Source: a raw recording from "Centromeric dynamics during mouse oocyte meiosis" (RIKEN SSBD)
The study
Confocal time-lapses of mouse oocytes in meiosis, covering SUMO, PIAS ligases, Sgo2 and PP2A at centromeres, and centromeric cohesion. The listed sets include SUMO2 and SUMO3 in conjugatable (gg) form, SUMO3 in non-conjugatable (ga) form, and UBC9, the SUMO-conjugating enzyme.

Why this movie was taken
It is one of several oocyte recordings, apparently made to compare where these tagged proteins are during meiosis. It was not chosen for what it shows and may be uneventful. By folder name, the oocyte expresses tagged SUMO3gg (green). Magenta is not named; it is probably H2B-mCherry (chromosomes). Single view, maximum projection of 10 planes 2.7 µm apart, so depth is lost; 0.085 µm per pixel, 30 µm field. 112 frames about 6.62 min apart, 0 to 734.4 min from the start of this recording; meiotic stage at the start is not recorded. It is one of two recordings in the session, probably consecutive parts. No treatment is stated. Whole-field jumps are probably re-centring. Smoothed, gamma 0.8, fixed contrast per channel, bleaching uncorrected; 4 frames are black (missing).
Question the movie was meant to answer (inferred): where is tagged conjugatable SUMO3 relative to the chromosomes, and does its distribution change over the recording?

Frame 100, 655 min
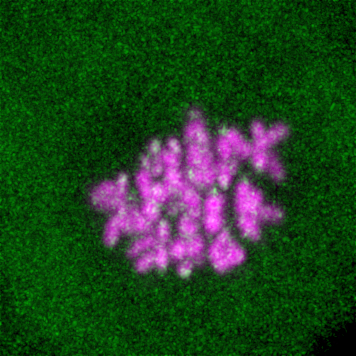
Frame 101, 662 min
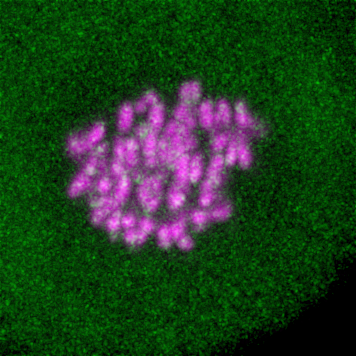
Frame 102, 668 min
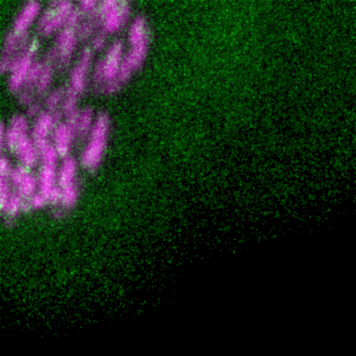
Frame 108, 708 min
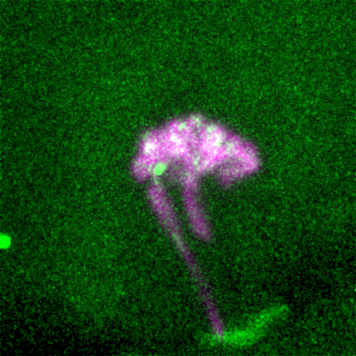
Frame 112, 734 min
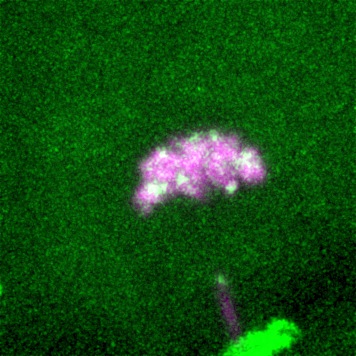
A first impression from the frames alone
An intense SUMO3 band builds at the division site and becomes the brightest SUMO3 structure in the movie. Seen: a faint stripe at 688 min becomes a bright band by 701 min and a thick one by 734 min, far above the chromosomes. Sister oocytes with conjugatable SUMO3 or SUMO2 also form one. Antibody staining elsewhere did not place SUMO-2/3 at the anaphase I midzone [PMC11496499], although that stage may precede this accumulation. Inference: the band may be SUMO conjugated to midbody proteins, or excess tagged protein trapped in a dense structure. Growth after furrowing fits the midbody better than early midzone recruitment.

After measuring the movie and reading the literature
SUMO3 builds up at the polar-body division site
In all three mouse egg cells filmed through this stage, fluorescent SUMO2 or SUMO3 collects in a bright plate at the neck between egg and polar body; it is probably the known midbody, but no midbody marker or non-attachable SUMO control was available, so the cause is untested.

The tests that would settle the cause could not be run: the non-conjugatable SUMO3 movie stops in prometaphase, and no movie carries a midbody marker. What follows separates what is seen from what is inferred.

Seen. A mouse oocyte's first division pinches off a small polar body, leaving a midbody between the two cells. In 3 of 3 oocytes filmed through this stage, two with SUMO3 and one with SUMO2, a bright green structure lies at that neck. In the main movie it is not detectable at frames 102-104, faint at 105, a 4.5 µm plate at 107, 7.3 µm at 108, and very bright by 110-112, going from 2.8 to at least 5.8 times local background. Local background stays flat and magenta hardly responds. Growth is seen in 2 of 3 oocytes; in the SUMO2 oocyte the structure sits at the frame edge and its onset cannot be timed.

Evidence against a strong reading. The faint stripe at frame 105 is barely above its surroundings. From frame 109 the band is cut by the image edge, and up to 46% of its pixels are clipped. At 107-108 it is only as bright as the chromosomes; it exceeds their mean from about 110. Debris saturates too.

Inferred. The site, the onset about 20 min after homologues separate and the chromatin bridge ending on it make a midbody structure likely (80%). Mouse oocyte midbodies have a centralspindlin cap bulging towards the polar body (PMC10654508). One SUMO3 oocyte shows a matching cup about 2 µm deep, but the main-movie band is almost flat (0.2-0.4 µm) and the third is truncated. Maximum projection can turn a tilted ring into an arc, so I put the cap at 40%. Projection cannot make the signal itself, since overlapping layers never exceed the brighter one.

Whether SUMO is conjugated there is untested. Trapped or non-covalently bound excess tag explains the same images (30%), and local translation is possible.

Novelty. The nearest paper opened, PMC7390632, states that SUMO accumulates at the midbody of dividing cells and shows SUMO2/3-modified KIF4A aids abscission. Mouse oocyte antibody staining found SUMO-2/3 only on chromosomes at anaphase I (PMC11496499), consistent with a late start; worm oocytes lose central-spindle SUMO in late anaphase. What is left is the live time course at the mouse first polar body, a new case of a known kind. The likely source paper (Ding 2018) and Wang 2010 could not be read, so even that may already be shown. The next step is SUMO3ga through telophase, then endogenous SUMO2/3 with MKLP1.

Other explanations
1. Unconjugated tagged SUMO trapped in, or bound non-covalently to, the dense midbody: about 30%. For: overexpressed tag, no telophase-stage control. Against: nothing decisive; gradual growth does not separate it from conjugation.
2. Local translation of the injected message at the midbody, which is translationally active (PMC10654508): about 8%. For: cytoplasmic green rises over these hours. Against: no test here; free product should diffuse.
3. Autofluorescent or bright debris in the cleft: about 7%. For: bright green blobs near cells (frames 103 and 108; a check, frame 102), and the SUMO2 wedge is at the field edge. Against: same site in 3 of 3, smooth band growing in place in 2 of 3.
4. Projection overlap of the two cells' cytoplasm: below 3%. Overlap of two layers in a maximum projection cannot exceed the brighter layer, yet the band reaches 2.8-5.8x background.
5. Bleed-through or display artefact: below 2% for presence (little magenta in the band; unclipped at frames 105-108). Clipping and cropping do affect late size and brightness.

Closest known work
Nearest opened: PMC7390632, which states that SUMO accumulates at the midbody in cytokinesis (citing Fu 2005, Nie and Boddy 2016, Pelisch 2017) and shows SUMO2/3-modified KIF4A promotes abscission in human cells. Same: SUMO at the midbody. Left as new: the place and time course in living mouse oocytes at the first polar body, for SUMO2 and SUMO3.
PMC10654508 (opened): mouse oocyte midbody and its MKLP1/RACGAP1 cap. Same: place and stage; curvature in one oocyte. Differs: the passages returned do not mention SUMO.
PMC3474960 (opened): review; in mammalian mitosis SUMO-1 goes to the midzone, SUMO-2/3 to chromosomes; the single fly SUMO reaches the midzone.
PMC11496499 (opened): SUMO-2/3 antibody in mouse oocytes, only on chromosomes at anaphase I; telophase not listed.
PMC6679583 (opened): worm oocyte GFP::SUMO peaks between chromosomes in early anaphase and is lost late; opposite timing.
PMC6138424 (opened): SUMO left at spindle centre in aberrant worm cases after ULP-1 depletion.
PMC4616058 (opened): SENP3 between separating chromosomes at anaphase-telophase I in mouse oocytes.
PMC8600141 (opened): review reporting septin SUMOylation and late cytokinesis (Ribet 2017; an attempt to open the original by id failed).
PMC3322456 (Wang 2010): attempted, not in the open collection. Yuan 2014: reference list only.

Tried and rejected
Control for conjugation: SUMO3ga_2_L7 reaches only prometaphase, as do SUMO3gg_2_L15 and UBC9_2_L26; absence of a band there is uninformative. Whole-frame object detection picked up debris and missed the faint stripe, so regions were set by hand, which is a selection step. In SUMO3gg_1_L15 those regions return only small spots or debris at frames 101-103; a very faint cup is visible by eye at 103. In SUMO2gg_1_L22 background outside the cell is near zero, so its ratios were discarded and a pixel count used. Loss of the cup by frame 110 in SUMO3gg_1_L15 may be focus, re-centring or disassembly; not claimed. No accumulation rate was fitted because of clipping, cropping and a missing frame. Projection: with 10 maximum-projected planes 2.7 µm apart, a tilted ring or disc can look like an arc or change apparent thickness, so shape and thickening are not reliable in 3D; projection cannot create the excess brightness. No averaging across cells was used.

